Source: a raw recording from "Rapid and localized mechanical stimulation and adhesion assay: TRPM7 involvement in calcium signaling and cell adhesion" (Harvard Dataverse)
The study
The authors vibrate the gel beside human umbilical vein endothelial cells (HUVECs) with a glass probe and measure intracellular calcium. One series varies the gel coating, and so adhesion; another uses siRNA against the ion channel TRPM7.

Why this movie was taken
It is one of many single-field recordings made to compare calcium signals between coatings. Here the 20 kPa polyacrylamide gel had 5% of the normal fibronectin and no crosslinker (file label FN, read as the paper's Low Fn); no siRNA. Left: DIC. Right: YPet/ECFP ratio of the Cameleon sensor (higher = more calcium), log colour scale: blue <=1.5, cyan 2.0, green 2.7, yellow 3.7, red >=5. Brightness follows sensor fluorescence; colour in dim areas is unreliable. 40x widefield, 37 °C, pixel about 0.4 µm (inferred). 19 unevenly spaced frames: 0, 30, 60, 90, 120, 264, 270, 280, 290, 300, 310, 320, 350, 380, 410, 440, 470, 500, 530 s. The stimulus (about 207 Hz, probe 6 µm from the cell edge by protocol) fell between frames 5 and 6, while imaging was paused; vibration is not filmed and probe position not logged. Channels smoothed, background-subtracted and aligned; no bleach or drift correction.

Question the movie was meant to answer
Does the calcium ratio of a cell on this weakly coated gel change after the vibration, and if so where, how much and for how long?

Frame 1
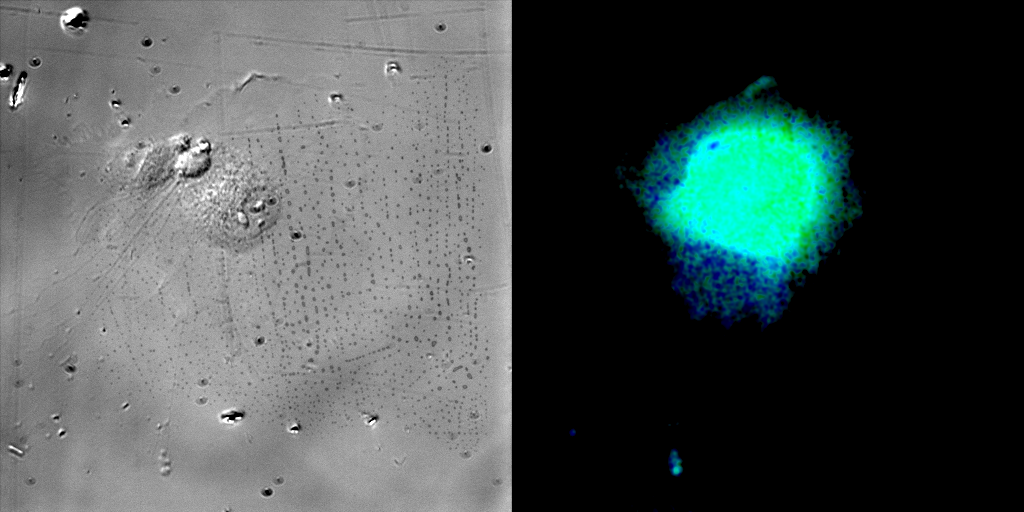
This is a HUVEC on a soft gel carrying little fibronectin. Its integrins grip that fibronectin and couple the gel to the actin cytoskeleton, so gel vibration should pull on the cell through these adhesions. In HUVECs on fully coated gels, such vibration lets calcium in through stretch-activated channels, and IP3-driven release from the ER spreads the rise across the cell (PMC3203865); TRPM7 is this study's candidate channel. Pumps in the plasma membrane and ER then restore the low resting level. Cameleon reports this because calcium-bound calmodulin folds the sensor and raises FRET from ECFP to YPet. The experiment asks whether sparse adhesion still transmits enough force to trigger a calcium signal.

Before stimulation, the cell appears to be at rest. The ratio is centred near 2.1 and nearly even across the sensor-bright region, which holds the granular body and nucleus and some of the smooth cytoplasm around them, with no hot spot or wave front; one frame cannot exclude slow oscillation. The DIC shows prominent nucleoli and fine straight fibres running away from the body, probably actin bundles or retraction fibres. Refractile rounded bodies lie against the cell, one matching a small low-ratio spot; they may be vacuoles, blebs or an attached dying cell. Beyond them sits a second, flatter granular mass, where the sensor signal drops sharply, so it is probably a neighbouring cell with less sensor. The thin periphery holds too little sensor for its lower, speckled ratio to mean lower calcium.

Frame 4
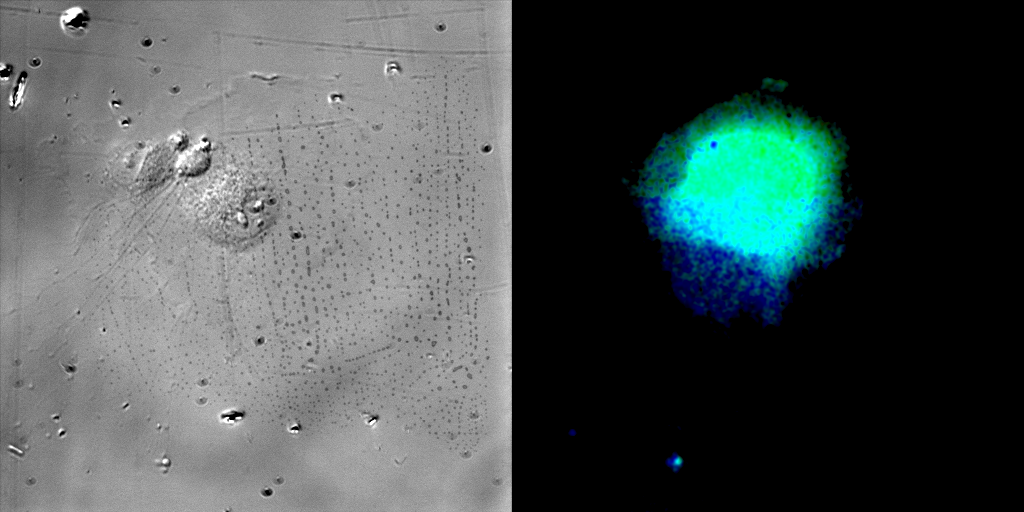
Before any vibration, the cell keeps its calcium near the resting level while its edge stays active. Over the first minute the ratio over the sensor-bright region barely changes, with a median of 2.14 to 2.17, which suggests that leak, entry and pumping are roughly balanced and argues against large, slow spontaneous oscillations.

In the latest frame, the half of the cell nearer the ruffling edge reads slightly higher, about 2.2, and the opposite half slightly lower, about 2.05. The step runs straight through bright region and thin periphery alike, unlike a spreading calcium wave, so an imaging fault such as uneven background is more likely than a regional calcium change. Either way, it adds uncertainty to the baseline.

The ridge at that edge, probably an actin-driven membrane ruffle, shifts along the margin and changes fold shape over these 90 s. Its matching patch of sensor signal shows that the cell spreads well beyond its granular body. The ruffle remodels without a clear calcium rise, so small shape changes later need not mean a response to vibration.

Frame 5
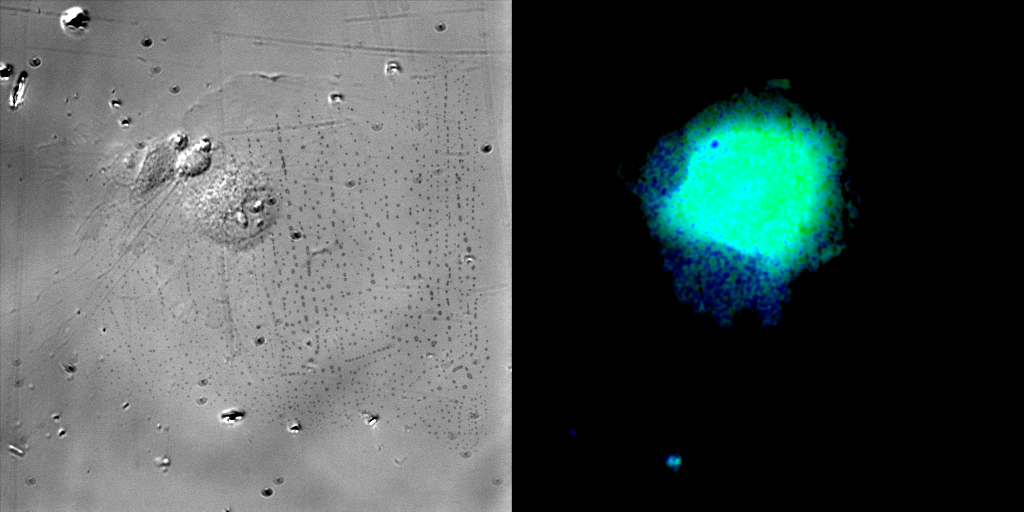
The HUVEC still holds its calcium near rest in this last frame before the vibration. The ratio is about 2.0 to 2.4 across the sensor-bright region, with a median of 2.14, and shows no hot spot or travelling front, so entry, leak and pumping probably remain in balance. The straight step seen 30 s earlier has gone, leaving a shallow gradient. The step was therefore probably a one-frame imaging fault, since cytosolic calcium would not be expected to divide along a straight line. Apart from that frame, each part of the cell has stayed within about 1% of its own average; the faulty frame moved regions by up to about 6%. In earlier work with this method a change within 10% counted as no response (PMC3203865), so a response should clearly exceed that.

The margin keeps remodelling slightly: the ridge and its matching sensor patch persist, while the body and the fibres stay in place, so the cell remains attached despite the sparse fibronectin. Whether those adhesions transmit enough force to raise calcium is still untested.

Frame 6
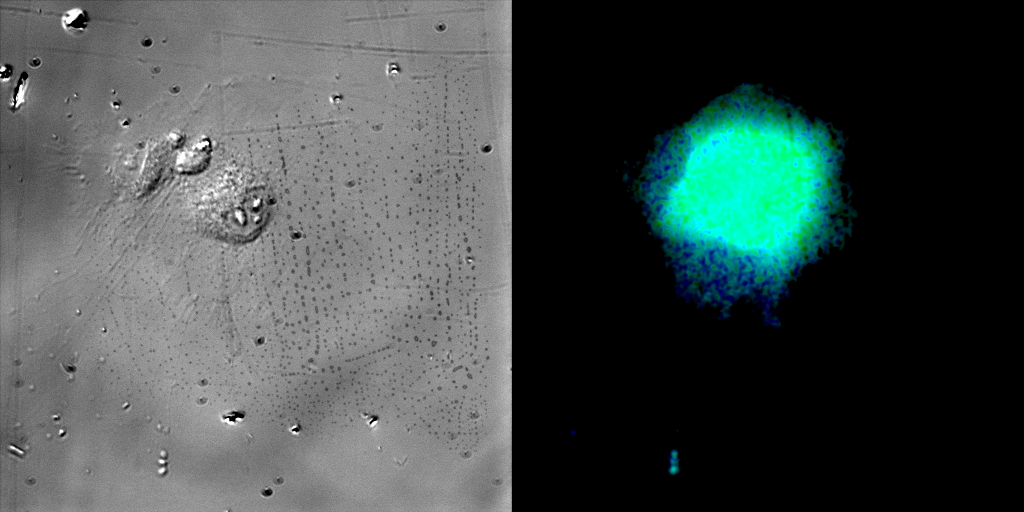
In this first frame after the vibration, acquired at 264 s by the recording schedule, the HUVEC shows no clear calcium response. The sensor-bright region reads a median of 2.16, against 2.13 to 2.17 before, with no hot spot or front. The third of the cell on the side of the long fibres reads about 2.5% higher, too little to separate from focus and background changes. The force may have been too weak to open enough channels through these sparse adhesions, or a response may still be delayed. A brief transient could also have ended, but by protocol imaging resumes right after the vibration, so the long gap is mostly probe placement; in companion recordings on fully coated gels, a local rise was still plain in the first frame afterwards.

The tall ruffle ridge has flattened, leaving only a faint fold along part of the margin. The granular mass beyond the refractile bodies now carries fine radial spikes along its outer margin, probably retraction fibres left as that edge starts to pull in. The long straight fibres have become fainter, and the dim sensor skirt on the side opposite the ruffle ends roughly 4 µm closer in, so part of the thin cell may have drawn back, although bleaching or refocusing could contribute. The nuclear region stands out in sharper relief, from refocusing or slight rounding. The cell remains spread and attached, so the vibration did not visibly detach it.

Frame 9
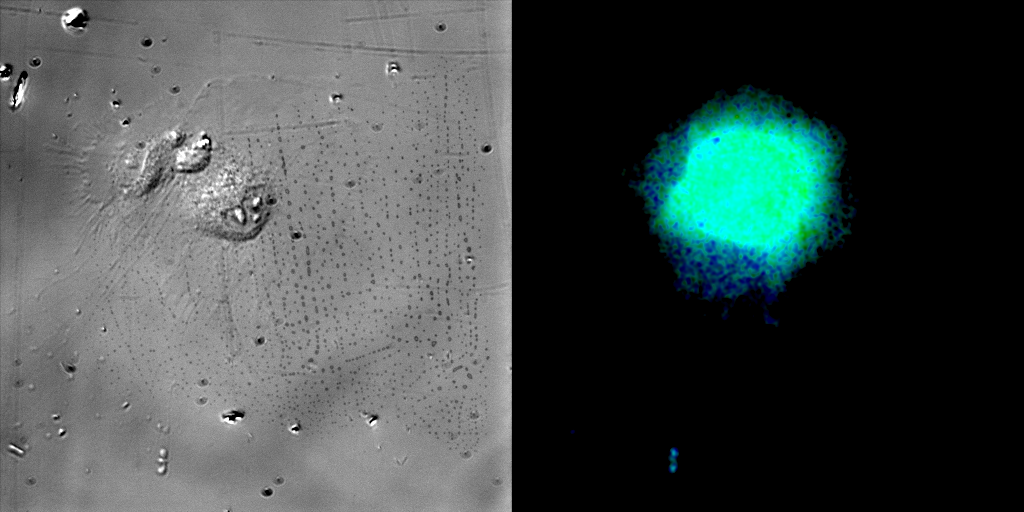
The HUVEC still shows no calcium response. By the recording schedule, these frames span 264 to 290 s and are now 6 to 10 s apart. Throughout, the median over the sensor-bright region stays at 2.14 to 2.16, with no hot spot or front, so entry, leak and pumping probably remain balanced. The 2 to 3% excess on the side of the long fibres is largely gone by 280 s and never becomes a focus of entry. This argues against a sustained entry phase or a slow rise beginning in this window. It does not exclude a transient that ended before imaging resumed, or a later one.

The low-ratio spot reappears faintly at the refractile rounded body beside the granular cytoplasm. It has stayed confined there rather than spreading, which fits a vacuole, bleb or attached debris better than local calcium clearance.

The granular mass beyond the rounded bodies keeps pulling in its outer margin: a scalloped edge becomes clear inside its radial spikes, while the nuclear relief stays constant, so slow retraction explains this better than a focus change. The HUVEC's nuclear region holds its place and its body stays spread, so the sparse adhesions still anchor it.

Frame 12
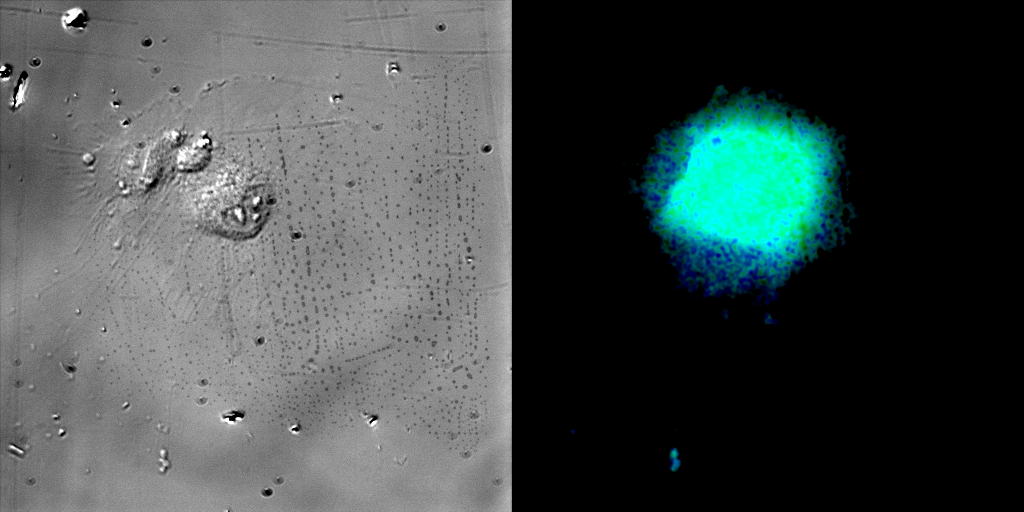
The HUVEC still holds its calcium near rest while the granular mass next to it begins to bleb. By the recording schedule these frames span 290 to 320 s. The median over the HUVEC's sensor-bright region stays at 2.11 to 2.14 throughout, with no hot spot or front. No delayed rise has therefore begun in this window.

A small rounded swelling grows at the base of the mass from 300 to 310 s and becomes a pair of smaller ones by 320 s. Within the same last 10 s a new one, roughly 4 to 5 µm across, balloons from the spiked outer margin. They are probably blebs, where pressure lifts membrane off weakened cortical actin; their round outline and growth within seconds fit this better than ruffling. The outer bleb carries no readable sensor signal, so calcium inside it is unknown. Without an unstimulated control, this activity cannot be credited to the vibration.

Along the HUVEC's own margin, a low ridge re-forms by 320 s near where the ruffle had been, and a dim sensor patch comes with it, which suggests that membrane and cytoplasm are folding or extending there again. The nucleus stays in place.

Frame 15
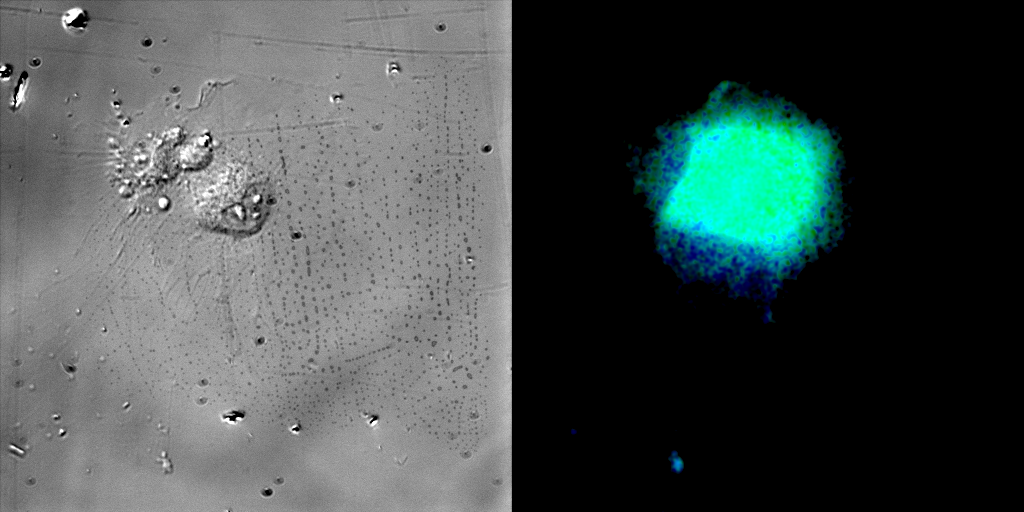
The granular mass beyond the refractile bodies goes from scattered blebbing to a dense crowd of blebs, with no readable calcium rise in the HUVEC. The prominent outer bleb has gone by 350 s, so it was short-lived. A cluster of rounded swellings forms by 380 s, and by 410 s they line the edge, with thin spikes still radiating outward, after the margin has pulled in by very roughly 10 µm since 320 s. This fits actomyosin contraction drawing in a weakly held margin, leaving retraction fibres while pressure lifts membrane off the cortex. Stress from imaging or early injury could look the same.

The HUVEC's ruffle builds from the low ridge seen at 320 s into a continuous fold by 350 s, is tallest at 380 s and curls by 410 s. It lies along a stretch of margin nearer the mass than before, and its sensor patch grows with it, so this edge extends or folds while the mass beside it contracts. The nucleus stays in place.

The HUVEC's sensor-bright region stays at a median of 2.12 to 2.15. It dipped by about 2% during the rapid imaging and is back at 350 s after a 30 s pause, which a reversible light effect on YPet could explain. Most of the blebs lie outside this region, so a local calcium signal in them could be missed.

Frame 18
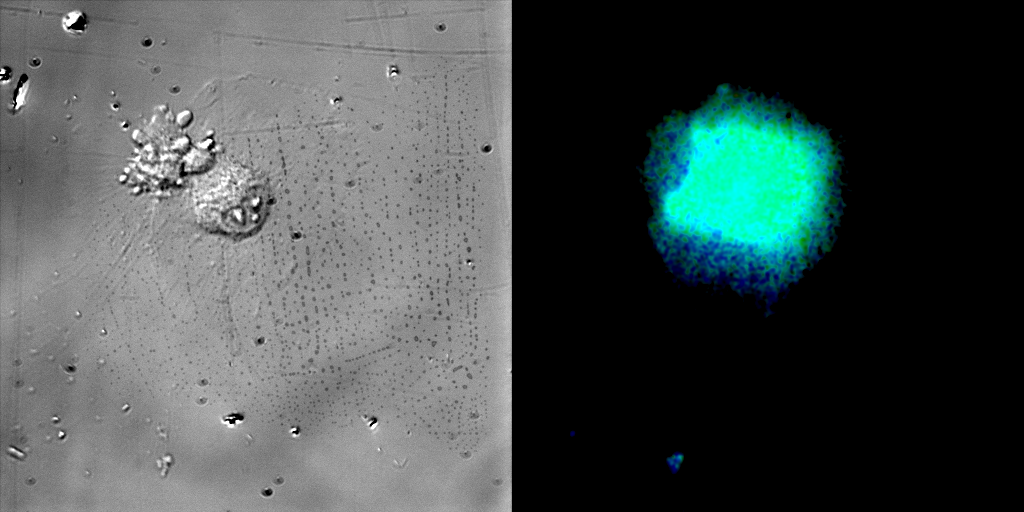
The compact mass beside the HUVEC's granular body contracts and blebs vigorously, while calcium in the HUVEC stays near rest. The crowded margin at 410 s draws inward over the next 90 s, loses most of its radiating spikes, and gathers into a grape-like cluster with larger blebs, several of them on a lobe that pushes toward the ruffle. Strong actomyosin tension and a weakened cortex would do this, in a cell that is losing its grip or dying.

The mass shrinks as a unit while the HUVEC nucleus stays put. Its dim sensor signal follows the shrinking outline, and the signal rises abruptly where the mass meets the HUVEC body despite how thick the mass now looks. It is therefore more likely a neighbouring cell with little sensor than the HUVEC's own margin, although a detaching lobe is not excluded. The ratio over it stays near 2.0, as before, but the signal is dim and some may spill over from the HUVEC. In other blebbing cells calcium rises only inside expanding blebs and falls as they retract (PMC7817837), a change that could not be resolved here.

The HUVEC's sensor-bright region reads a median of 2.13 to 2.15. Its ruffle collapses into a tight curl at 440 s and then flattens. Neither the violent contraction next door nor the edge remodelling is accompanied by a readable calcium rise in the HUVEC.

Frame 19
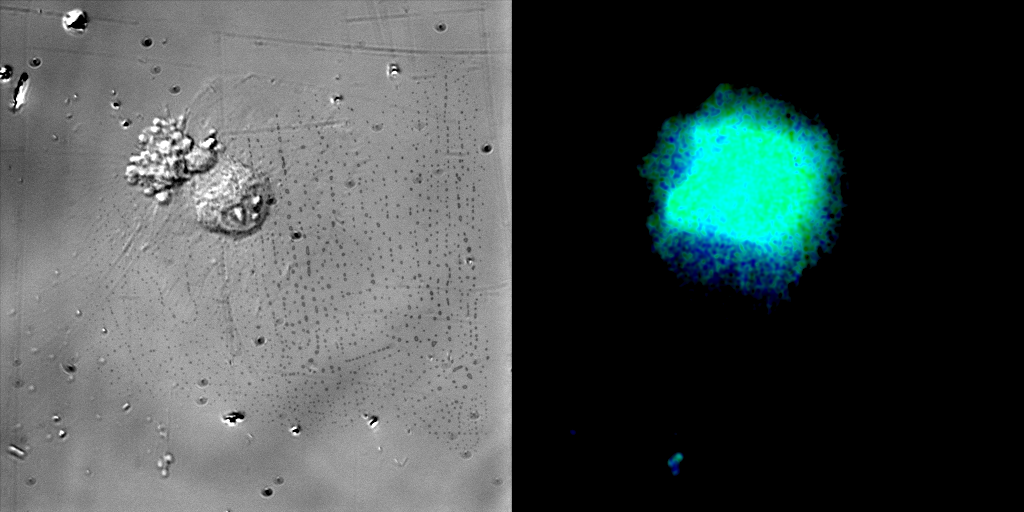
The blebbing mass keeps remodelling while calcium in the HUVEC stays near rest to the end of the recording. The large outer blebs seen at 501 s have gone 30 s later, the lobe that carried them has drawn back, and mostly smaller, more uniform blebs cover a rounder, more compact mass, with one larger bleb at its edge. This turnover suggests that actin and myosin still reassemble under bulging membrane and pull it back, which fits active contraction better than passive swelling. Dying cells can do the same, because caspase-cut ROCK1 drives forceful contraction and blebbing in apoptosis (PMC8087448). Its sensor signal is too dim to show its calcium level reliably.

The HUVEC's nucleus holds its place, and its sensor-bright region reads a median of 2.11, about 1.5% below the pre-stimulus level, a drift small enough for bleaching. The movie therefore shows no sustained or delayed calcium rise from 264 to 530 s. It cannot exclude a brief transient before imaging resumed. Weak force transmission through sparse adhesions could explain the absence, but one cell, without a test that its sensor responds, cannot establish it.

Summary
HUVEC integrins link the gel to the actin cytoskeleton, so vibration could open stretch-activated calcium channels, IP3-driven ER release could spread the rise (PMC3203865), and pumps would restore rest. From 0 to 120 s, Cameleon read a median of 2.13 to 2.17 over the sensor-bright region while a marginal ruffle remodelled. The same level was present at 264 s, the first frame after the stimulus, and persisted to 530 s at 2.11 to 2.16, without a clear rise, hot spot or front.

Shape changed more than calcium. The ruffle had flattened by 264 s, re-formed along a neighbouring stretch from 320 s, was tallest at 380 s, then flattened again. A flat granular mass beside the HUVEC body, present from the start, carried radial spikes at its margin by 264 s, began to bleb around 300 to 310 s, was crowded with blebs by 410 s and had drawn into a compact cluster by 530 s, probably through actomyosin contraction. It is probably a neighbour with little sensor, though a lobe of the same cell is not excluded. The nucleus stayed in place, but the long fibres became less distinct across the gap, and the dim sensor skirt opposite the ruffle receded by several micrometres.

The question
The calcium ratio of this HUVEC does not measurably change after the vibration. The median stays within about 2% of the pre-stimulus level, and the largest regional changes are about 3% up at 264 to 270 s and 4% down at the end. Both fall inside the 10% limit that earlier work with this method counted as no response (PMC3203865). There is therefore no location, size or duration of a response to report.

A transient that ended before 264 s cannot be excluded. By protocol imaging resumes right after the stimulus, however, and in two companion recordings on full fibronectin a local rise was still plain in the first frame and gone within about 20 s, so a response of that kind would probably have been caught. Low adhesion is a plausible cause but not an established one: of two other low-fibronectin recordings, one cell stayed flat and another rose strongly for minutes, and a cell on an uncoated gel also responded. The unlogged probe position and this cell's untested sensor remain alternatives.

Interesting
First, the adjacent mass contracts and blebs within minutes while the HUVEC's calcium stays near rest. It could be a dying neighbour or a detaching lobe. I am confident of the contraction, fairly confident that it is a separate cell, and unsure of the cause. Retraction was already under way at 264 s and the movie cannot say whether the stimulus started it. Membrane and nuclear dyes, annexin V with a caspase reporter, myosin inhibition and unstimulated controls would help separate these.

Second, the ruffle disappears and returns without a readable global calcium change. Local Rac-driven actin assembly could suffice, though a small or brief calcium signal could be missed. I am moderately confident of this dissociation. Faster membrane-targeted calcium imaging with an actin marker, plus Rac inhibition or calcium chelation, would test it.

Third, the nuclear region has sharper relief after the gap, while nearby long fibres fade, fine folds appear and the far sensor skirt pulls in. Redistributed tension or slight rounding could cause this, but refocusing and bleaching are strong alternatives and my confidence is low. Z-stacks, live actin imaging and bead-based traction measurements through the stimulus would distinguish them.

